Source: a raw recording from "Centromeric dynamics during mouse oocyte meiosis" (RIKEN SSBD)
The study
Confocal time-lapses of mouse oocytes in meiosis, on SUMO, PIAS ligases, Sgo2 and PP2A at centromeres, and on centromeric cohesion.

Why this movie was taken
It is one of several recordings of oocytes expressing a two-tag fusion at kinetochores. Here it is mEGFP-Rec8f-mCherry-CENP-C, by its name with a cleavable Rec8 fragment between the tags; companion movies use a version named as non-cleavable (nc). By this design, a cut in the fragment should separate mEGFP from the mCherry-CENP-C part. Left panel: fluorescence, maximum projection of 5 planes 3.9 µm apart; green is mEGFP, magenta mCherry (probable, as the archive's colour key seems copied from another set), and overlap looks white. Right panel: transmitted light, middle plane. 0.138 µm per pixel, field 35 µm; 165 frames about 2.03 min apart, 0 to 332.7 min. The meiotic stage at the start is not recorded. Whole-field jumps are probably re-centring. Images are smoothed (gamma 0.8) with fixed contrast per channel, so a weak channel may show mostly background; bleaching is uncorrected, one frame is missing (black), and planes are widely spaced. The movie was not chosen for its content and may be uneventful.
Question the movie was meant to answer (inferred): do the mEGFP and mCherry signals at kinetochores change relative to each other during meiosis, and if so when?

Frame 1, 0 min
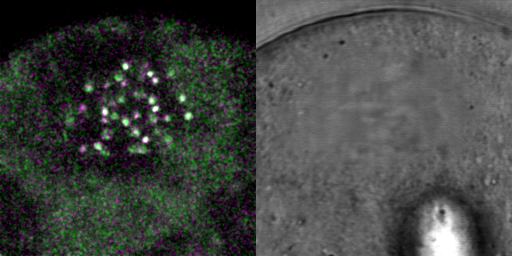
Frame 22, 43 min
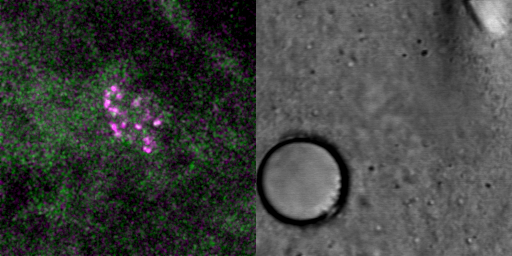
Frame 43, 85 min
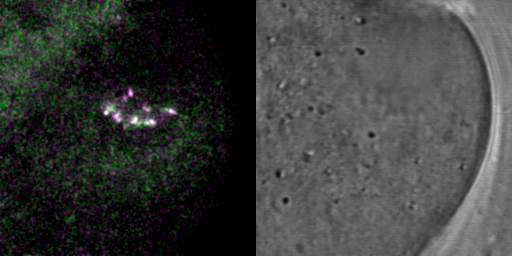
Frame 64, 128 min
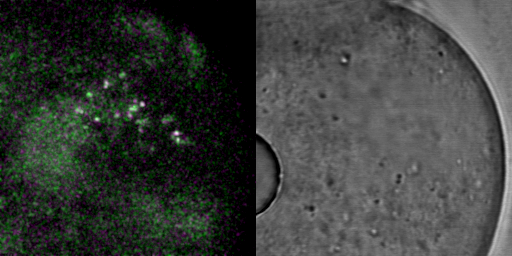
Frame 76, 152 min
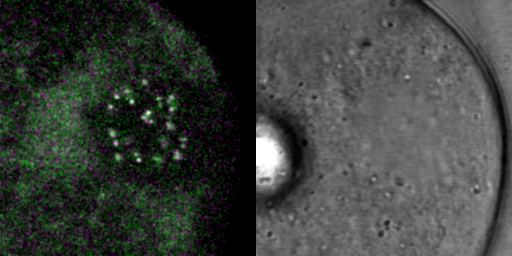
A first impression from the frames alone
Intact sensor returns while mCherry falls, pointing to CENP-C fusion turnover at the MI-MII transition. Seen: from 57 to 85 min spots change from mCherry-dominated to balanced. By note measurements mEGFP rises about 40 per cent while mCherry falls about a third. A cut molecule cannot regain mEGFP, so uncut fusion must arrive unless the optics mislead. Inference: a burst of CENP-C loading or exchange may accompany the switch from meiosis I to meiosis II kinetochores, and it begins only after a lag. Fast steady exchange is less easy to reconcile with the long low plateau unless the cytoplasmic pool is also cut, or separase stays active locally.

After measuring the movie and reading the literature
Cut kinetochore sensor is renewed after anaphase I
In one mouse egg cell (the only one filmed that could show it), a kinetochore protein whose green tag was cut off at the first meiotic division regained nearly its starting green-to-red ratio within about two hours, most simply because uncut copies replaced the cut ones.

The recovery described here rests on one oocyte, and the tests that would prove turnover (FRAP, photoconversion, translation block) cannot be run on these files.

At anaphase I both separating kinetochore sets turn from white to magenta, as expected if separase cuts the Rec8 linker and mEGFP leaves while mCherry-CENP-C stays. The retained set then regains green. With gamma undone and all kinetochore pixels integrated, the ratio goes from 1.16 to 0.33 at frames 20-23, then 0.61, 0.90 and 1.19 by frames 61-75. A slope needing no background subtraction agrees. Allowing for the drift of five movies without a dip, recovery is roughly 86-106%.

Parts of the first reading fail. Integrated mCherry does not fall in frames 29-43 (370 to 386). There is no long plateau: the ratio falls until frame 22 and rises straight after. Absolute sums are fragile: both channels drop together by frames 54-60, with shrinking spot area, so the mEGFP gain is not held in absolute terms.

Could processing make this? The movie is a maximum projection of five widely spaced planes, smoothed and display-scaled, and that does distort absolute intensity. It is unlikely to make the ratio change: two of two uncleavable oocytes, processed the same way, pass anaphase, compaction and re-centring with binned ratios of 0.98-1.07, and after anaphase their ratio hardly depends on brightness. The three other cleavable movies never reach anaphase, so there is no replicate.

A cut molecule cannot regain its tag, so uncut fusion probably arrived. Rebinding of freed fragments is not excluded but is unlikely. Whether the uncut copies come from an existing pool or fresh synthesis is unseen. A burst is not needed: constant exchange (about 36 min) fits with R2 0.91. Exchange switched on only when cutting stops fits nearly as well on the integrated ratio but worse on the slope, and a two-rate fit puts the faster rate early. The slope series, fitted from the trough, mildly prefers a 13-16 min lag. One uncleavable oocyte shows no net surge of signal.

The nearest paper opened is PMC8942963, where CENP-C is mobile in chicken interphase cells and slower in mitosis; fly oocytes exchange CENP-C in prophase. Mouse separase sensors on chromatin are read for cleavage. What remains new is a single-cell indication that a CENP-C fusion is replaced between meiosis I and II in a mouse oocyte. The source paper could not be read and may already plot this ratio.

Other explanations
1. Optical, focus or overlap effect on the ratio. Against: 2 of 2 uncleavable oocytes stay flat through anaphase while integrated intensity varies 1.6- to 4-fold, with weak ratio-intensity dependence (rho -0.20 and -0.08). Before anaphase in one of them rho is -0.52, mixed with time drift, but the ratio spans only 0.86-1.13. About 4%.
2. Delayed burst or switch-on of CENP-C loading at the MI-MII change. For: the slope fit from the trough prefers a 13-16 min lag (dAIC -2.6 to -5.8); switch-on nearly ties on the integrated ratio; a CDK1-site mutant of CENP-C is more mobile in DT40 cells. Against: integrated ratio needs no lag; two-rate fit puts the faster rate early; in 1 uncleavable oocyte retained totals show no net surge (380, 311, 378). About 15%, within replacement.
3. Freed mEGFP-Rec8 fragment rebinds. Not testable here. The fragment lacks CENP-C, so near-complete return is unlikely. About 7%.
4. mCherry bleaching or slow mCherry maturation. Drift in 5 movies is at most 1.27-fold over the recording against about threefold here in 40 min. Maturation lag needs new molecules anyway. About 4% alone.
5. Selective loss of cut molecules with no arrival. Against: mEGFP triples to frame 43 with mCherry flat; for: absolute sums are focus-sensitive and both channels fall by frames 49-60. About 5%.

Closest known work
Nearest: PMC8942963 (opened passages): CENP-C FRAP in chicken DT40; mobile in interphase, slower in mitosis (residence over 400 s, maximum recovery 0.62), CDK1-site mutant more mobile. Same: CENP-C exchange. Differs: mitotic cells, FRAP. It also quotes Hemmerich 2008 for human cells.
PMC10721191 (opened passages): CENP-C exchanges in Drosophila oocyte prophase I. Same: oocyte and exchange. Differs: species and stage.
PMC12436617 (opened passages): chromosome-targeted Scc1 sensor in mouse oocytes, cut at anaphase I, separase re-inhibited after. Differs: anchor; no sensor recovery in the passages read.
PMC12017502 (opened passages): H2B-anchored Scc1 and Rec8 sensors in mouse MI. Differs: anchor; no turnover reading in the passages read.
PMC4191886 (opened passage): centrosomal separase sensor, stably bound by FRAP.
PMC8629431 (opened passages): separase cuts centromeric REC8 in mouse MI; no CENP-C turnover in the passages read.
PMC9656630 (opened passages): review; separase active in MI, then inactivated.
Left as new: the same kind of exchange indicated for a CENP-C fusion between meiosis I and II in one mouse oocyte, with an approximate rate.

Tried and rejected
Median spot heights: unreliable once spots merge; replaced by integrated signal and slope. mCherry fall in frames 29-43: not found in integrated signal. Long plateau before a burst: not found; monotonic fall then rise, though the slope fit mildly favours a lag. Different exchange rates before and after cutting stops: not required, and not able to exclude switch-on. Intensity-dependent ratio bias: weak after anaphase in 2 uncleavable oocytes. Repeated frames: none in the window. In 160212_mut_L6 the camera follows the polar body before the egg set reappears, so its absolute intensities were not used.

